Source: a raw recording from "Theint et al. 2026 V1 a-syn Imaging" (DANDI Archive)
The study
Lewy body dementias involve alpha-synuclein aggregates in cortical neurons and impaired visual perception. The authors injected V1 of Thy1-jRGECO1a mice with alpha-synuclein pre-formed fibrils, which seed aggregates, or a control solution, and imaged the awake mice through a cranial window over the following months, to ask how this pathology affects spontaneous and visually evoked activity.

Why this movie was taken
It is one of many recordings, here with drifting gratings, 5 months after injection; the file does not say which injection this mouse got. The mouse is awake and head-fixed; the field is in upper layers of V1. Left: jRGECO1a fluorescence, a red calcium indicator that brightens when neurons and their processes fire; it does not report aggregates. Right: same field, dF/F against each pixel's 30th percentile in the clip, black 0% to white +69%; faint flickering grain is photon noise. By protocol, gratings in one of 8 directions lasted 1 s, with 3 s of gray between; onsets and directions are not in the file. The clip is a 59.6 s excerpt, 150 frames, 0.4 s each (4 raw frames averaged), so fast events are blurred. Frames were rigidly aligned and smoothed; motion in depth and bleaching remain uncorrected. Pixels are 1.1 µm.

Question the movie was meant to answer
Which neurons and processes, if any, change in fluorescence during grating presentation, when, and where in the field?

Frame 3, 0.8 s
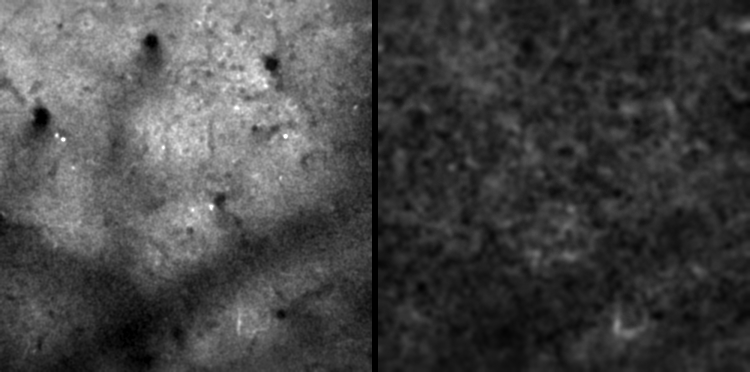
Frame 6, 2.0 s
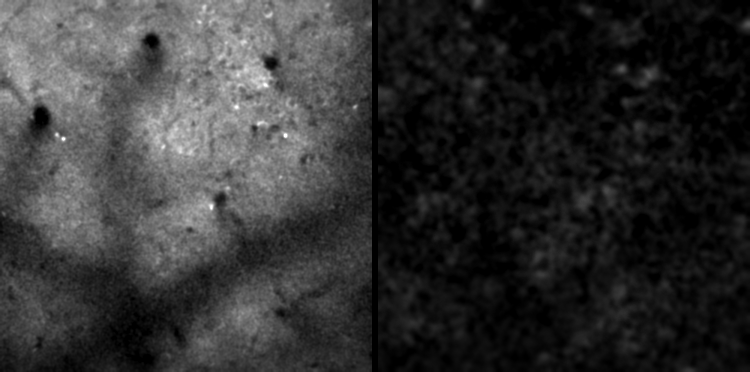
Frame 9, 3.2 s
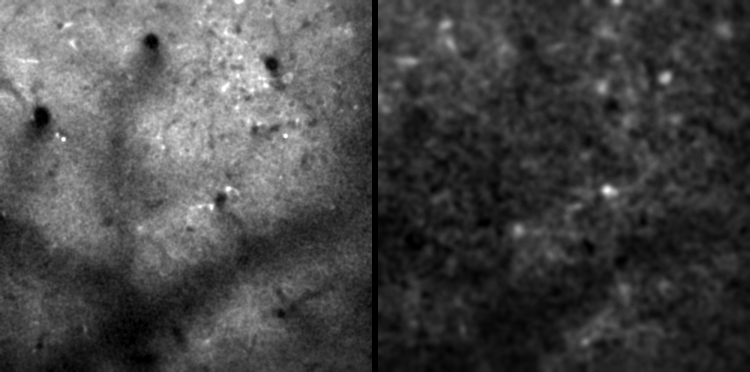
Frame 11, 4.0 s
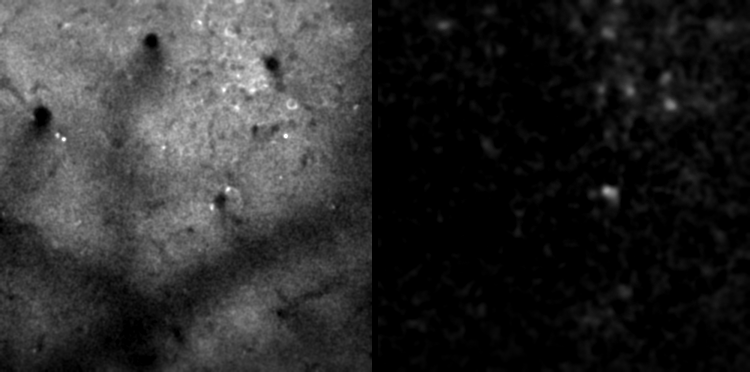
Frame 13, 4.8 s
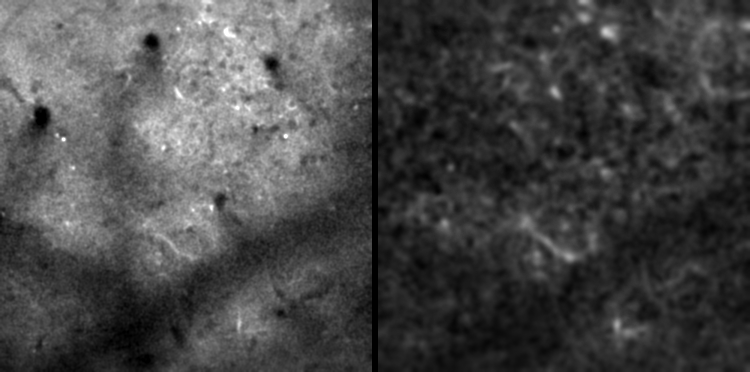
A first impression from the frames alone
Grating-window responses recur every four cycles (16 s), as if orientation repeats in a fixed order. Seen: number the locked cycles from 0 at 0.8 s. The soma left of center brightens in cycles 3, 6, 7 and 11. The edge cell is clearest in cycles 0, 4, 8 and 12, and also appears in 1 and 9. The processes above the shadow light up in cycles 1, 9 and 13. Within each set, most intervals are four or eight cycles. Known: eight directions contain four orientations, and many V1 cells prefer an orientation. Inference: if directions step in order, the same orientation returns every four cycles and the same direction every eight. These structures could then be orientation-tuned with different preferences, although the notes said tuning could not be read from this clip. The pattern was found after the fact from few events, and direction order is unknown.

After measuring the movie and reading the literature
V1 response pattern repeats every four gratings
In two recordings from one mouse's visual cortex, but in neither of two other mice, the pattern of cells that lights up at each 4-second cycle returns every fourth cycle (16 s), as expected if orientation-tuned neurons saw gratings in a fixed repeating order, although the stimulus log that could prove this was not available.

Neurons in mouse primary visual cortex prefer particular grating orientations. If gratings come in a fixed order, a tuned cell should fire at regular multiples of the stimulus cycle. The first reader suspected this from three structures. The decisive check, against the stimulus log or the full recording, could not be run, so the recurrence is seen and its cause inferred.

Two of the three named structures hold up alone. The cell at the right edge gives its four largest mean responses at cycles 0, 4, 8 and 12. The soma left of centre fires at 3, 7 and 11, but also at 6. The processes light up at 1, 9 and 13, not at 5, and fall short alone.

Because these were chosen after the fact, I tested the whole field. Response maps four, eight and twelve cycles apart resemble each other more than maps at neighbouring lags (p=0.001); no other period from two to six works. Masking the named structures leaves the effect (p=0.004). Of 123 automatically picked spots, 25 follow the four classes where about 6 would by chance, and 14 survive correction; between responses, none does. A second recording of the same mouse repeats it: 14 of 14 cycles decoded, against 11 of 14 here. Neither spontaneous movie shows it, although processed identically, so averaging, alignment and excerpting are not the cause. A vertical shift of about 0.3 pixel differs by class here, but is too small and does not repeat.

The rule is counted in one mouse. Mouse 627 is driven by the gratings but shows no stimulus-specific pattern at all; mouse 866 is not locked. Those nulls are uninformative, and nothing can be said of the dataset.

A stepped order is suggested: cycles two apart, which would be orthogonal gratings, are the least alike, and the three decoding errors went to an adjacent class. On temporally distant lags this is borderline (p about 0.05; up to 0.20 unfiltered). Direction came out negative: opposite-direction pairs are as alike as same-direction pairs, so four repeating stimuli would look the same. One analysis misled, because detrending produced false eight-cycle peaks even in a spontaneous movie; it was redone.

The record gives eight directions but no order; the paper could not be opened. The nearest paper opened, PMC6181368, already shows orientation tuning with this reporter in this area, and rotating sequences are published too (PMC9981605). What remains is a protocol fact: in this mouse, an apparently fixed order leaves a readable four-cycle signature. Effects of expectation or adaptation are speculation.

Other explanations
1) Chance pattern picked after the fact: under 1%. Whole-field test, masking, split halves and second recording agree.
2) Random or block-random directions: about 3% in this mouse, as no fixed lag is predicted. Untested in the others.
3) Endogenous 16-s rhythm (vasomotion, arousal): about 2%. No effect between responses or in spontaneous movies; global brightness does not vary by class.
4) Motion or focus: about 1%. A 0.3-px vertical class difference exists in the main movie (p=0.016) but not in the second.
5) Fixed order of another four-valued feature, or only four stimuli: about 10%; not separable here. Orientation is favoured by the eight-direction protocol.
6) Processing of the raw data: under 1%. Averaging 4 raw frames (10 Hz to 0.4 s), rigid alignment, smoothing and excerpting were the same in the spontaneous movies, which are null, and averaging over 0.4 s cannot create a 16-s recurrence. Excerpting limits the count to 14-15 cycles (at most 4 per class) and cuts off cycle 15. I measured the left (fluorescence) panel, so the 30th-percentile baseline of the right panel plays no part.

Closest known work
Nearest: PMC6181368 (opened, passages). Thy1-jRGECO1a mice, two-photon V1 layer 2/3, gratings in 8 directions, tuned cells and OSI shown. Same reporter, area and stimulus class; differs in anaesthesia, known stimulus identity and somata.
PMC7092962 (opened, passages): orientation and direction selectivity by depth in mouse V1; direction selectivity weaker superficially, in line with lag 4 equalling lag 8. Differs in 16 directions and long blanks.
PMC9981605 (opened, passages): V1 gratings rotating predictably or at random; expectation changes gain. Same kind of ordered sequence; 30-degree steps, faster, with surprise trials.
PMC8643497 (opened, passages): cortical imaging in a synuclein model; my word search hit only its references.
What is left as new: only that presentation order leaves a readable four-cycle signature in these unlabelled recordings, which is a fact about the protocol rather than new biology.

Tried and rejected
Against the reading, or uninformative:
- Mouse 627 (rec_16236117): strong 4-s locking (55.5x) but contrast 0.008, p=0.34, decoding 1/14, 7 of 157 spots (null 7.8). Map similarity at its onset phase shows no excess over other phases (SD 0.038 against 0.034-0.051), so stimulus-specific patterns are not resolvable. This neither supports nor shows a random order.
- Mouse 866 (rec_16236210): no 4-s locking (ratio 1.0), decoding 1/14, 10 of 170 spots (null 8.5). Without a spatial filter its contrast is p=0.048, gone with filters (0.10-0.20).
- Soma's out-of-class response at cycle 6; processes silent at cycle 5 and p=0.058; edge cell also responds at 1, 9, 13.
- First-half templates missed 1 of 7 in the main movie (cycle 14).
- Direction periodicity: no gain over four cycles. Stepping: borderline, p up to 0.20 without a filter.
- Excess of similar maps at onset phase: clear in the main movie; modest in rec_16236218 (SD 0.081 against 0.049-0.074).
- Quadratic detrending made a false lag-8 peak in all 5 movies it was run on, so those p values, ROI counts included, were discarded and redone without detrending.
- Matching preferences between the two recordings of mouse 899: vessels look different and the best tile match is 0.64 against 1.0 for self; partial overlap was not formally excluded.

